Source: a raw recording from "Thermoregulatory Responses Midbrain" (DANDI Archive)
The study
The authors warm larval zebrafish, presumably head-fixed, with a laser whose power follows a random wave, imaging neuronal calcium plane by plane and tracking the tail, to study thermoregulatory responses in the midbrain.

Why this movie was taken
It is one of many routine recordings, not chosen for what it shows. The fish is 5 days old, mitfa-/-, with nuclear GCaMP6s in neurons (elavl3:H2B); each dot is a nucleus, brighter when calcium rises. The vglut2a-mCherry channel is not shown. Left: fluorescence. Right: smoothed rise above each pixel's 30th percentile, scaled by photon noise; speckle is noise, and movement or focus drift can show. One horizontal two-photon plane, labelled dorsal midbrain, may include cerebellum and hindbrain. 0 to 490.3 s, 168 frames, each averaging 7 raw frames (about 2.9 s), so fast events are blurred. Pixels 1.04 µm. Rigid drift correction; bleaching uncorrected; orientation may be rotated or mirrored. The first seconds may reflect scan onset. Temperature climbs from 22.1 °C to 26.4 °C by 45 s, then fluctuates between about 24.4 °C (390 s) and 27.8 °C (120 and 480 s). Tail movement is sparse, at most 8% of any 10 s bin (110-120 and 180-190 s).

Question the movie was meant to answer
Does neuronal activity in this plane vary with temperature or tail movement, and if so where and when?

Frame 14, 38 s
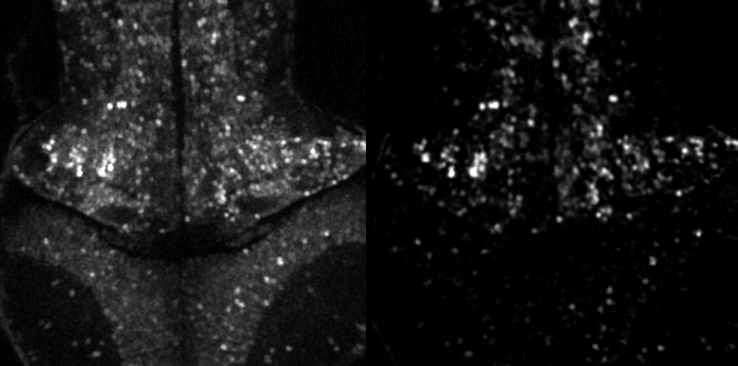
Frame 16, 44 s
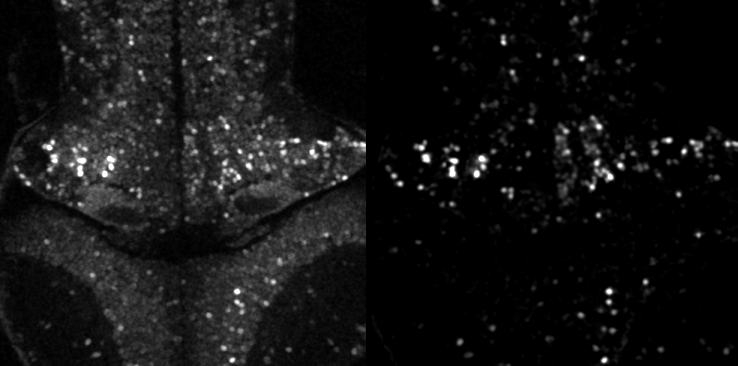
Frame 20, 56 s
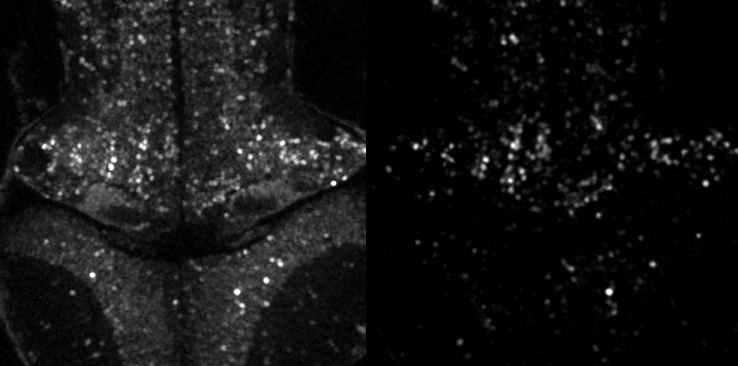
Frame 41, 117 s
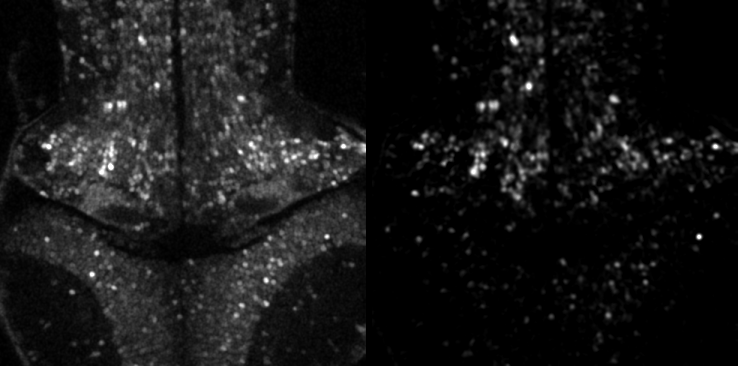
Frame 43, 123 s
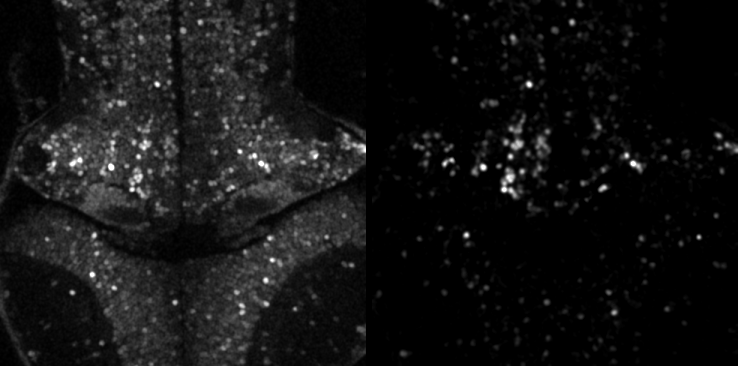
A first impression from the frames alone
Neighbouring wing cells may split warming into a rate signal followed by a warm-state signal. Seen: two sets of nuclei a few cell diameters apart appear at different phases of the same warm wave. One outer set is bright during steep rises (82, 344, 443, 476 s). Slightly more medial nuclei are dim or weaker then. They are bright late in or after rises: 26-44 s, about 250, 264-294, 349-358 and 481-490 s. They look largely dark at 138-238, 305-335 and 376-443 s. The notes treat the second set as having drives of its own, and the summary leaves level coding unresolved. Inference: the second set could be a lagged or integrated warmth signal computed beside a derivative signal. Main weakness: four of its epochs overlap swim bursts (38, 276, 352, 484 s), and it is not clear at the 120 s peak. Its activity at 26, 264 and 294 s lies outside bursts.

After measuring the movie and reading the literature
Intermingled zebrafish hindbrain cells signal warming in sequence
In a young zebrafish being gently warmed, five hindbrain cells flashed while temperature was rising, and four cells in the same small region lit up about 6-9 seconds later and mostly stayed on while it was warmer than in the previous half minute or so.

What failed or could not be run comes first. No adjacent plane of this fish and no heat steps without swimming were available. The order of the two signals repeated clearly in one of five other fish, was inconclusive in fish 3, failed in fish 14, and the two ventral movies were no fair test. Whether the later signal is adapted warmth or a desensitising level signal is unsettled.

In this larva, warmed by a randomly varying laser, nuclei in the lateral rostral hindbrain (probably cerebellum; no atlas registration) followed warmth in two ways. Five chosen nuclei flash during steep rises, averaging 3.1 z units at 82, 344, 443 and 476 s while four others sit at 0.3. Those four follow, at 1.1-2.6 in the epochs the first reader named, and are dark at 138-238 and 376-443 s. They lag by 6-9 s in 19 of 20 pairs. Chosen blind to the tested half, the lag holds at +2 and +3 frames, strongly in one half (0.60) and weakly in the other (0.27). The reader was wrong that the late set misses the 120 s peak, and only partly right on geometry: the types are intermingled, no nearer to each other than shuffled labels.

Swimming was the reader's main worry. It uniquely explains at most 6% of variance in any of the nine cells, against 23-49% for temperature. Late cells light before the first swim burst and keep their tuning in burst-free frames. Drift is small, and late cells can switch off within a frame, so neither drift nor slow indicator makes the plateau. Averaging to 2.9 s is shorter than the lag.

'Warm state' is less secure. Late cells are bright at 23.5-25.4 C in the first ramp but dark later at 25.2-26.2 C, favouring warmth relative to the recent past. Yet in the second half absolute level fits all four better than the held-out adapted model (0.64-0.68 against 0.51-0.62), and time constants shift between halves. Two groups fit better than one among 28 wing nuclei, but a continuum is not excluded.

The source paper (PMC10310322) already separates rate-of-heating hindbrain cells from slow-heating cells, mostly forebrain, and concedes that its 10 s window may be too short. What I did not find described is both types intermingled here, in a fixed order. Whether late cells integrate the rate cells or receive warmth in parallel is untested; prediction favours each model in a different half. It is a real local example of a known division of labour.

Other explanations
1. Swimming or arousal as main cause: 0.05. Against: at most 0.063 unique R2 in 9 of 9 cells. For: motor alone explains 0.28 of cell 103,173 and 0.18 of 80,160, so some added motor input is likely; tail data are only 10 s means.
2. Absolute level with early desensitisation: 0.3. For: second-half fits above. Against: late cells bright at 23.5-25.4 C in the first ramp, dark at 25.2-26.2 C at 138-238 s.
3. Slow calcium decay: 0.03. Late cells start after rate cells peak and can fall from 2.2 to 0.6 in one frame.
4. Drift or focus: 0.02.
5. Continuum rather than two classes: 0.3. Time constants spread from 2 to 200 s across the plane; in the wings the gap is visible but rests on 28 cells.
6. Late cells integrate rate cells versus parallel input: undecided. Held-out r 0.33/0.88 for integrated rate cells, 0.54/0.75 for filtered temperature. The better model differs by half.

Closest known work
Nearest, opened: PMC10310322 (source, same data). Same: rate-of-heating hindbrain cells and slow-heating cells as separate classes. It also cites the group's earlier rate-of-change (2018) and integration-of-temperature (2019) neurons; those papers were not found in the searches and not opened. Left as new: both types intermingled in lateral rostral-hindbrain wing tissue, with a measured order and time constants beyond 10 s.
PMC10624821 (opened in part): Drosophila phasic rate-of-change cells beside cells tracking absolute temperature; insect, non-adapting tonic class.
PMC6936144 (not opened, abstract only): zebrafish hindbrain eye velocity-to-position integrator; analogy only.

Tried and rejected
Swim drive. Drift and slow decay. Leaky integral of burst activity: r at most 0.28. Special adjacency of rate and late cells: no better than shuffled labels. Integration of rate cells versus filtering of temperature: inconclusive. Counts against other fishes' temperature traces in this plane: rate class 6 vs 0, 8-60 s class 31 vs mean 3.4 (max 7), 90+ s class 17 vs 7.0, so the slowest class is not trusted. Choosing cells by time constant partly builds in a lag; hence the shifted-stimulus null, of which few shifts were usable. Processing: averaging 7 raw frames (2.9 s) blurs onsets but hits both sets equally and is shorter than the lag; display clipping and gamma flatten peaks but cannot order cells; choosing example epochs could exaggerate the contrast, so whole traces and held-out halves were used.

